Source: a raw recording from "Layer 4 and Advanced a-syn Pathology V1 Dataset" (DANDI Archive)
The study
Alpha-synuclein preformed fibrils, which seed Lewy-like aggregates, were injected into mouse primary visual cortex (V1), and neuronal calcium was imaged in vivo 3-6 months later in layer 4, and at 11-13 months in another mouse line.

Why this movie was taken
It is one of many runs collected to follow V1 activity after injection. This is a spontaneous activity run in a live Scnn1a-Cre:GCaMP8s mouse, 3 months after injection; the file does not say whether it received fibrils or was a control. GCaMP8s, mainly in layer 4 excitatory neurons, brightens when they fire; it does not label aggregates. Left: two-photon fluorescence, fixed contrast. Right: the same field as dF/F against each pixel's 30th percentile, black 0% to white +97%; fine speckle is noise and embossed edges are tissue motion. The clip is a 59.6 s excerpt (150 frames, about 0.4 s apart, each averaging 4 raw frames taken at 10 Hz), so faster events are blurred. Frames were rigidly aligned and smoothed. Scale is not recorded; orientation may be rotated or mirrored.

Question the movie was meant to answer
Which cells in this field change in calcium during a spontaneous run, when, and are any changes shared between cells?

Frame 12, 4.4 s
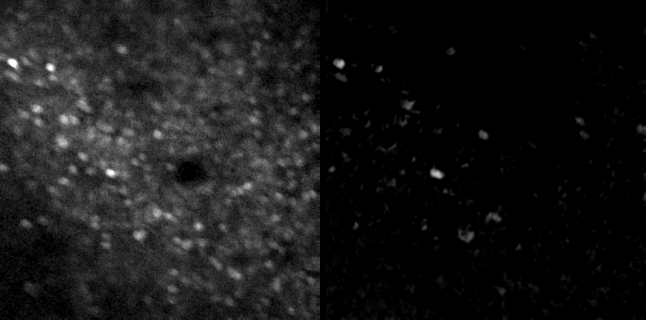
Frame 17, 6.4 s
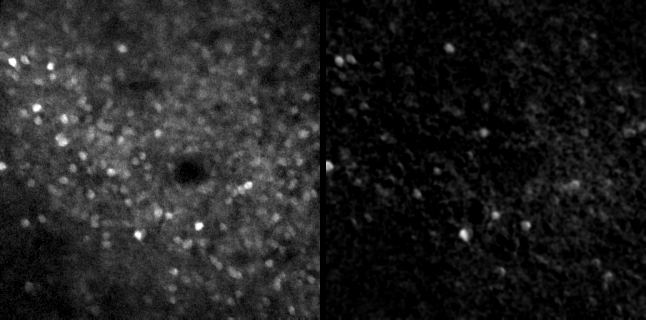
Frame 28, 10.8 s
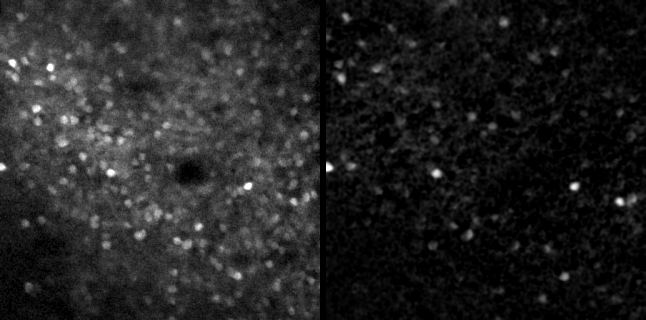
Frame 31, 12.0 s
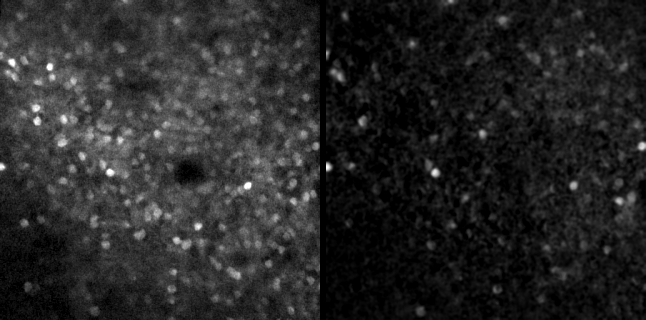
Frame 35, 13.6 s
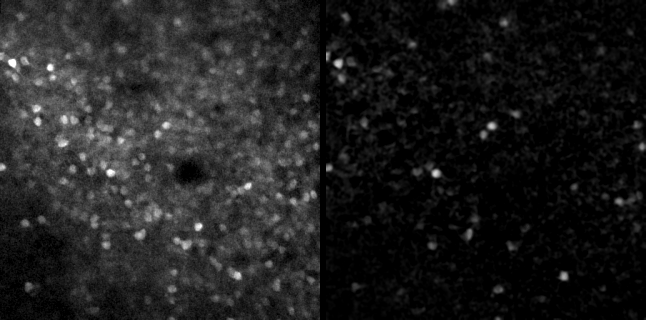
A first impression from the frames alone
Much the same arc of neurons seems to be raised again and again in the first half, which may be a recurring ensemble or a recurring depth. Seen: in the arc raised together at 23.6-25.2 s, several members sit where raised cells also appear at 10.0 s, including a middle arc cell and the innermost one. Weaker signals lie at the same places at 3.2 s and 15.2 s. The near-vessel neuron is raised at all of these times. The notes treat these as separate local events and mainly blame focus for the 23 s one. Inference: either a small group of layer 4 cells shares a recurrent or thalamic drive that recruits it in unequal amounts, or the tissue keeps returning to one depth that sharpens these cells. Near-vessel activity is strong enough at 0-3 s and 15-17 s that focus alone is an unlikely cause for that cell, but focus could explain the arc. I matched cells by eye on the sheets.

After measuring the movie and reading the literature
Three neurons brighten together, perhaps partly through focus
In one minute of spontaneous activity, two neurons of an apparent arc and one beside it brightened together four times, but after allowing for changes shared with distant quiet tissue only two of the four events still involve most of the group.

The first reader proposed that an arc of layer 4 cells is raised repeatedly in the first 25 s, through an ensemble or a recurring depth. The control that matters most came out mixed. When the signal shared with quiet pixels more than 60 px away is removed, 4 of 4 core cells still peak at 10.0 s and 3 of 4 at 24 s, but only 2 of 4 at 3.6 s and 1 of 4 at 15.6 s. A four-fold recurrence independent of focus is therefore not shown.

The repeated brightening itself is real. Two arc cells, including the innermost, and one cell beside the arc peak together at 3.6, 10.0, 15.6 and about 24 s. A blind search of 126 ROIs recovers exactly this triple, and 0 of 60 shifted data sets contain any such triple. A further arc cell joins at 3 of 4 times once display clipping is avoided. The rest of the arc does not follow: one cell peaks alone at 21.6 s, another only at 3.6 and 24 s. The near-vessel cell is raised at all four times but peaks only at the last two. The six-cell arc is not exceptional among neighbouring groups over the first 22 s.

Focus alone remains a poor fit to the 10 s and 24 s events. The brightening is in isolated soma-sized spots, and the innermost cell and flanker hardly change at two abrupt motion frames, although a third core cell does. Distant pixels predict little of their rise, yet predict two thirds of one cell's rise at 15.6 s. Shared neuropil can look the same as shared depth; no z-stack exists to separate them. At 15.6 and 24 s, 8 of 9 widely spread followers also peak; at 10 s only 1 does. Excess pairwise co-variation occurs in 4 of 4 other movies, without a focus control there.

Processing could not place separate soma spots at these cells, but it limits the claim. Rigid alignment leaves depth changes in. Averaging four frames to 0.4 s blurs order and could merge successive firing into apparent synchrony. Clipping hides the near-vessel cell's opening peaks. The 30th-percentile baseline sets heights, not peak times. A 60 s excerpt of a 300 s run gives only four events.

The likeliest reading is ordinary spontaneous co-activity with a shared optical or neuropil component; its cause is untested. Recurring groups are known in layer 2/3 of visual cortex (PMC8376248). What is new is at most one unproven layer 4 example, and nothing bears on pathology because injection status is unknown.

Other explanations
1. Return to one focal depth as main cause: about 30%; as contributor, more likely than not at 15.6 s. For: residual results above; quiet pixels more alike at event pairs than at equal lags (r 0.02-0.12, percentiles 81-98 over both regions); far pixels predict A2 with CV R2 0.58 and 0.34 of its 0.51 rise at 15.6 s; an uncontrolled 7-regressor fit removed most event prominences, leaving A6 at 10 and 24 s and B15 at 15.6 s. Against: that predictor gives A6 0.02, -0.01, 0.12, 0.06 of observed 0.16, 0.26, 0.23, 0.48 at the four events, and B15 0.01, -0.07, 0.10, 0.11 of 0.20, 0.25, 0.66, 0.26, while recovering 0.117 of a 0.140 dip in 60 control ROIs; A6 and B15 change only -1.4 to -0.1 SD at motion frames 12 and 103, though A2 changes -5.4 and -2.5; motion-template projection is -0.05 to 0.15 at the events versus 0.67-0.70 at motion frames. Quiet pixels may hold neuropil activity, so their removal can also remove real activity. The decisive test, a z-stack or structural marker, cannot be run here.
2. Chance alignment of slow transients: about 5% (0 of 60 shifts; only four events).
3. In-plane motion or neuropil contamination as main cause: about 5%; residual shifts <0.6 px and similar in all quadrants, but neuropil is not flat at 10 s.
4. Fibril-related synchrony: untestable, injection unknown.

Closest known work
Nearest opened: PMC8376248 (eLife 2021; passages). Same: co-active groups in spontaneous activity of mouse visual cortex by two-photon calcium imaging, recurring. Differs: layer 2/3, GCaMP6, awake mice on a wheel with locomotion recorded, weeks, no fibrils. Left as new: only one small example in a layer 4-targeted line, unproven against focus.
PMC8643497 (Brain Commun 2021; passages). Same: fibril seeding, pairwise correlation against circular shifts. Differs: striatal seeding, layer 2/3 of S1, 9 months; correlation raised during whisking, not in stationary epochs.
PMC7318612 (J Physiol 2020; passages). Same: focus changes mimic activity; says ~10 um somata change relatively little for a few microns. Differs: synapses, with an anatomical depth marker.
PMC6971207 and PMC6557841: search results only, not opened.

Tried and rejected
Seven-regressor depth fit without cross-validation: regressors contain activity; replaced by blocked cross-validation, and its adverse result is reported. Gaussian widths as focus measure: fits slid to neighbours. Left-panel centres of A1 and A4: clipped; dF/F panel and, for A4, unclipped rim used. Participation correlations between events 0.20-0.58: no null, not used. Finding the group in other movies: fields differ. Sliding the event pattern (arc 4 of 7 versus 0) was post hoc; superseded by the blind triple search.

